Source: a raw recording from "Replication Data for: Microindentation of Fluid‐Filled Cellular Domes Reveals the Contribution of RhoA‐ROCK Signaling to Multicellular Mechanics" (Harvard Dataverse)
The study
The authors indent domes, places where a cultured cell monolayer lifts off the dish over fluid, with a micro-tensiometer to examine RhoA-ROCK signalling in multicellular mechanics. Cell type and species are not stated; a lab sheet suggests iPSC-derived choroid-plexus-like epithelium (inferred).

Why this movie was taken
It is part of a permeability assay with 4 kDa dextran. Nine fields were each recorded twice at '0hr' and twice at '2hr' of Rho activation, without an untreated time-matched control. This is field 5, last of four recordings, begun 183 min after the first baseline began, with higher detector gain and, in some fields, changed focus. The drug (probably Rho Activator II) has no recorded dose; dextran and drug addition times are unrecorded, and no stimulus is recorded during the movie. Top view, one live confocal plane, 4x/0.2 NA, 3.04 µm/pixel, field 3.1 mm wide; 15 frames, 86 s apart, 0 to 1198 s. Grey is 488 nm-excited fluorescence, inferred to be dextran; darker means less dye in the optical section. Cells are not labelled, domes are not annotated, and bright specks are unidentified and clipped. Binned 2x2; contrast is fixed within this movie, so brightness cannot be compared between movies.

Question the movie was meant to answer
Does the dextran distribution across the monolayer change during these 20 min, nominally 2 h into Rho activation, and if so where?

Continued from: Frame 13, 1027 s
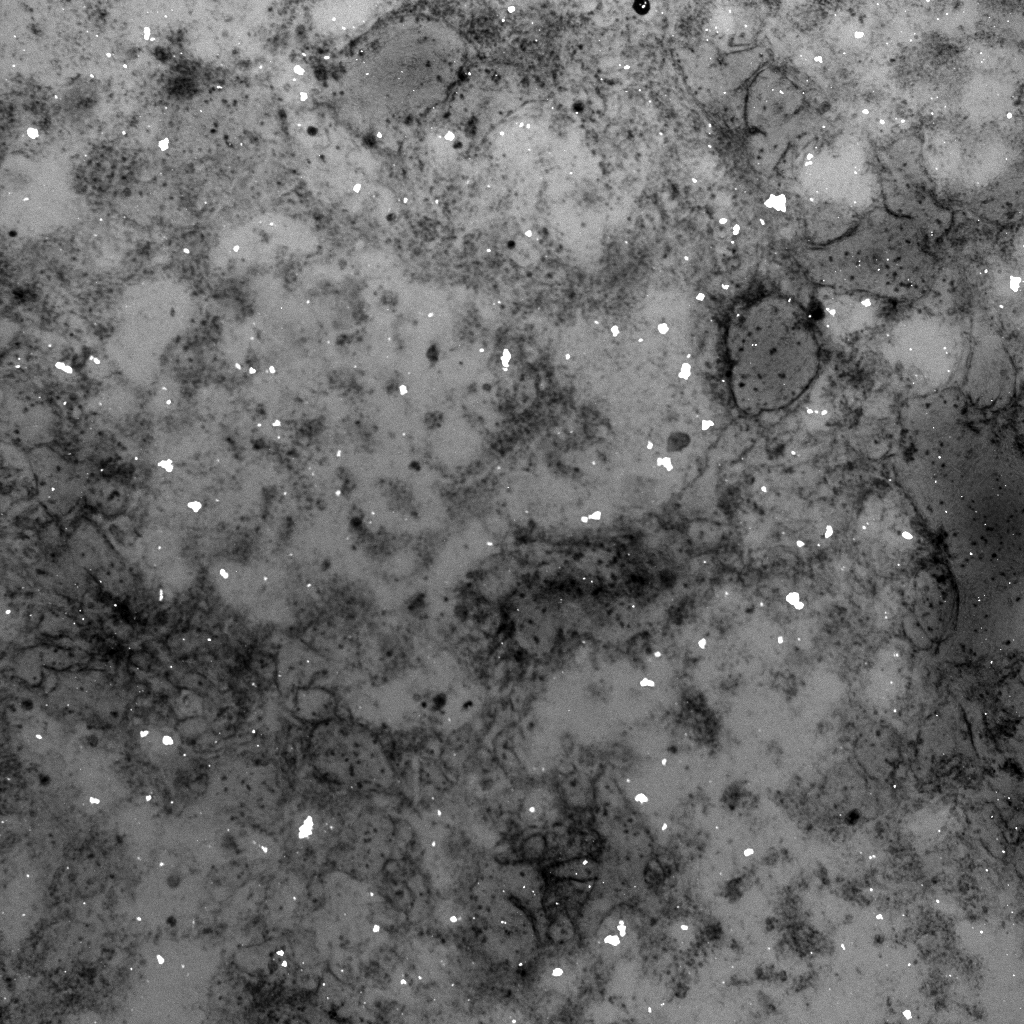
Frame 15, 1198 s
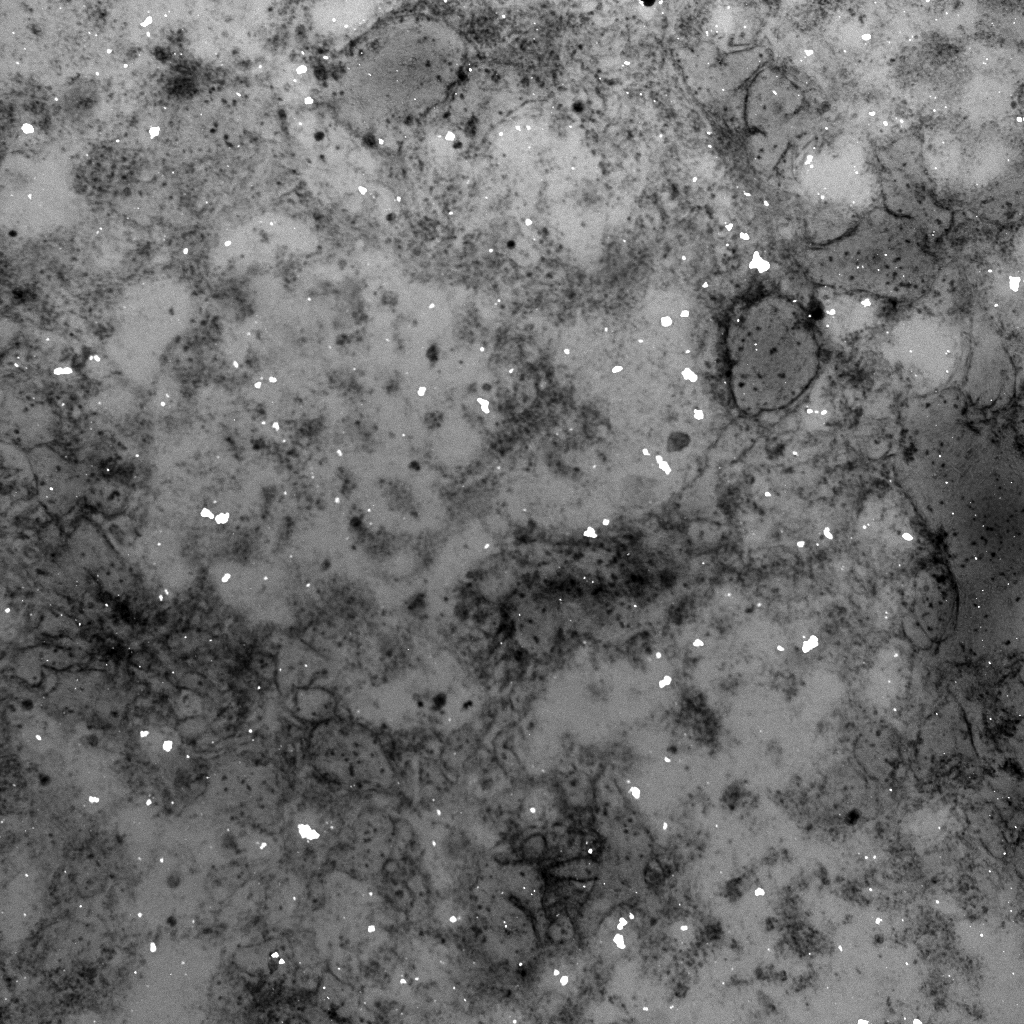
The epithelium ends the recording with its architecture intact: no dome swells, shrinks or bursts, and the oval keeps its rim, outline and granules. The dextran pattern is almost, but not exactly, what it was at the start. Beyond the field-wide brightening, the oval's interior has gained about 3% over 20 minutes and a similar dim compartment near the upper edge about 2%, while the pale fluid beside the oval has slightly lost. The lower flank of the dark folded tissue below the oval has gained more, about 8%, without moving. The right-hand compartment's small gain matches that of nearby pale fluid. The walls therefore still restrict dye if the dimness is real, and slow seepage into some dim spaces is possible; slowly changing haze or focus could also lift them. Neither shows what Rho activation did earlier.

The sharp round body has left the field by 1112 s and is partly back at its upper edge by 1198 s, so it is loose or floating rather than part of the sheet.

The clump above the oval moves about 190 µm toward the oval's upper rim, faster in the second step, while another moves down and then back. Unsteady flow in the medium would do this without any tissue contraction.

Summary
This epithelium, probably choroid-plexus-like, separates dextran-containing medium from fluid beneath it. In other dome-forming epithelia, ion pumping draws water under the sheet and tight junctions retain it, while RhoA-ROCK-driven myosin tension can stiffen cells or strain those junctions. Here the tissue kept its architecture from 0 to 1198 s. An oval compartment about 300 µm wide, probably a dome, kept its dark rim, outline and granules; a larger dim compartment at the right edge kept its outline. Neither shrank, swelled or burst. The whole field brightened by several percent, unevenly in time, which is probably mostly instrumental or haze. Beyond this, the oval's interior rose slowly by about 3%, a dim compartment near the upper edge by about 2%, and the lower flank of the dark folded tissue by about 8%. A faint, straight-edged patch below and beside the oval was present from the first frame and did not change. Loose clumps moved throughout, often in opposing directions, over stationary tissue, so the medium was probably circulating.

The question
The movie answers this partly. To the eye, the dextran pattern does not change: the same compartments with nearly the same dimness appear at 0, 342, 685, 856 and 1198 s. Measured against the field-wide drift, there is a small, gradual relative brightening in the oval, in the upper dim compartment and along the lower flank of the dark folded tissue, while the pale fluid beside the oval does not share it. The right-hand compartment rises no more than nearby pale fluid. This fits slow dextran entry into some spaces, but slowly changing haze, focus or overlying dye could also do it. Rapid filling through a wide new break is not seen. Without a time-matched untreated control, the movie cannot show what Rho activation did.

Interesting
1. Some dim spaces brighten slowly and others hardly at all. In two other fields of the same run, some dark compartments also brighten more than their surroundings while others do not, so domes may differ in leakiness. Confidence is low to moderate, because the change is a few percent and haze is not excluded. Confocal z-stacks with an inert, membrane-impermeant reference dye of much larger size would separate seepage from haze.

2. Neighbouring compartments hold different tones for 20 minutes, the right-hand one being darker than the oval. Their barriers may differ in tightness, or they may simply differ in height and overlying tissue. The difference in tone is clear; its cause is uncertain. Bleaching dextran inside each lumen and timing recovery, with ZO-1 staining afterwards, would test permeability.

3. Clumps near the oval move in opposing directions, one reaching about 3 µm/s. Convection is most likely. Choroid plexus cilia are mostly non-motile, with weak, randomly oriented beating around birth that is poorly suited to driving directional flow (PMC4325912), so ciliary flow is an unlikely alternative unless these iPSC-derived cells are immature. Tracking beads at several heights under tight temperature control, imaging cilia, and comparing with a cell-free dish would distinguish them.

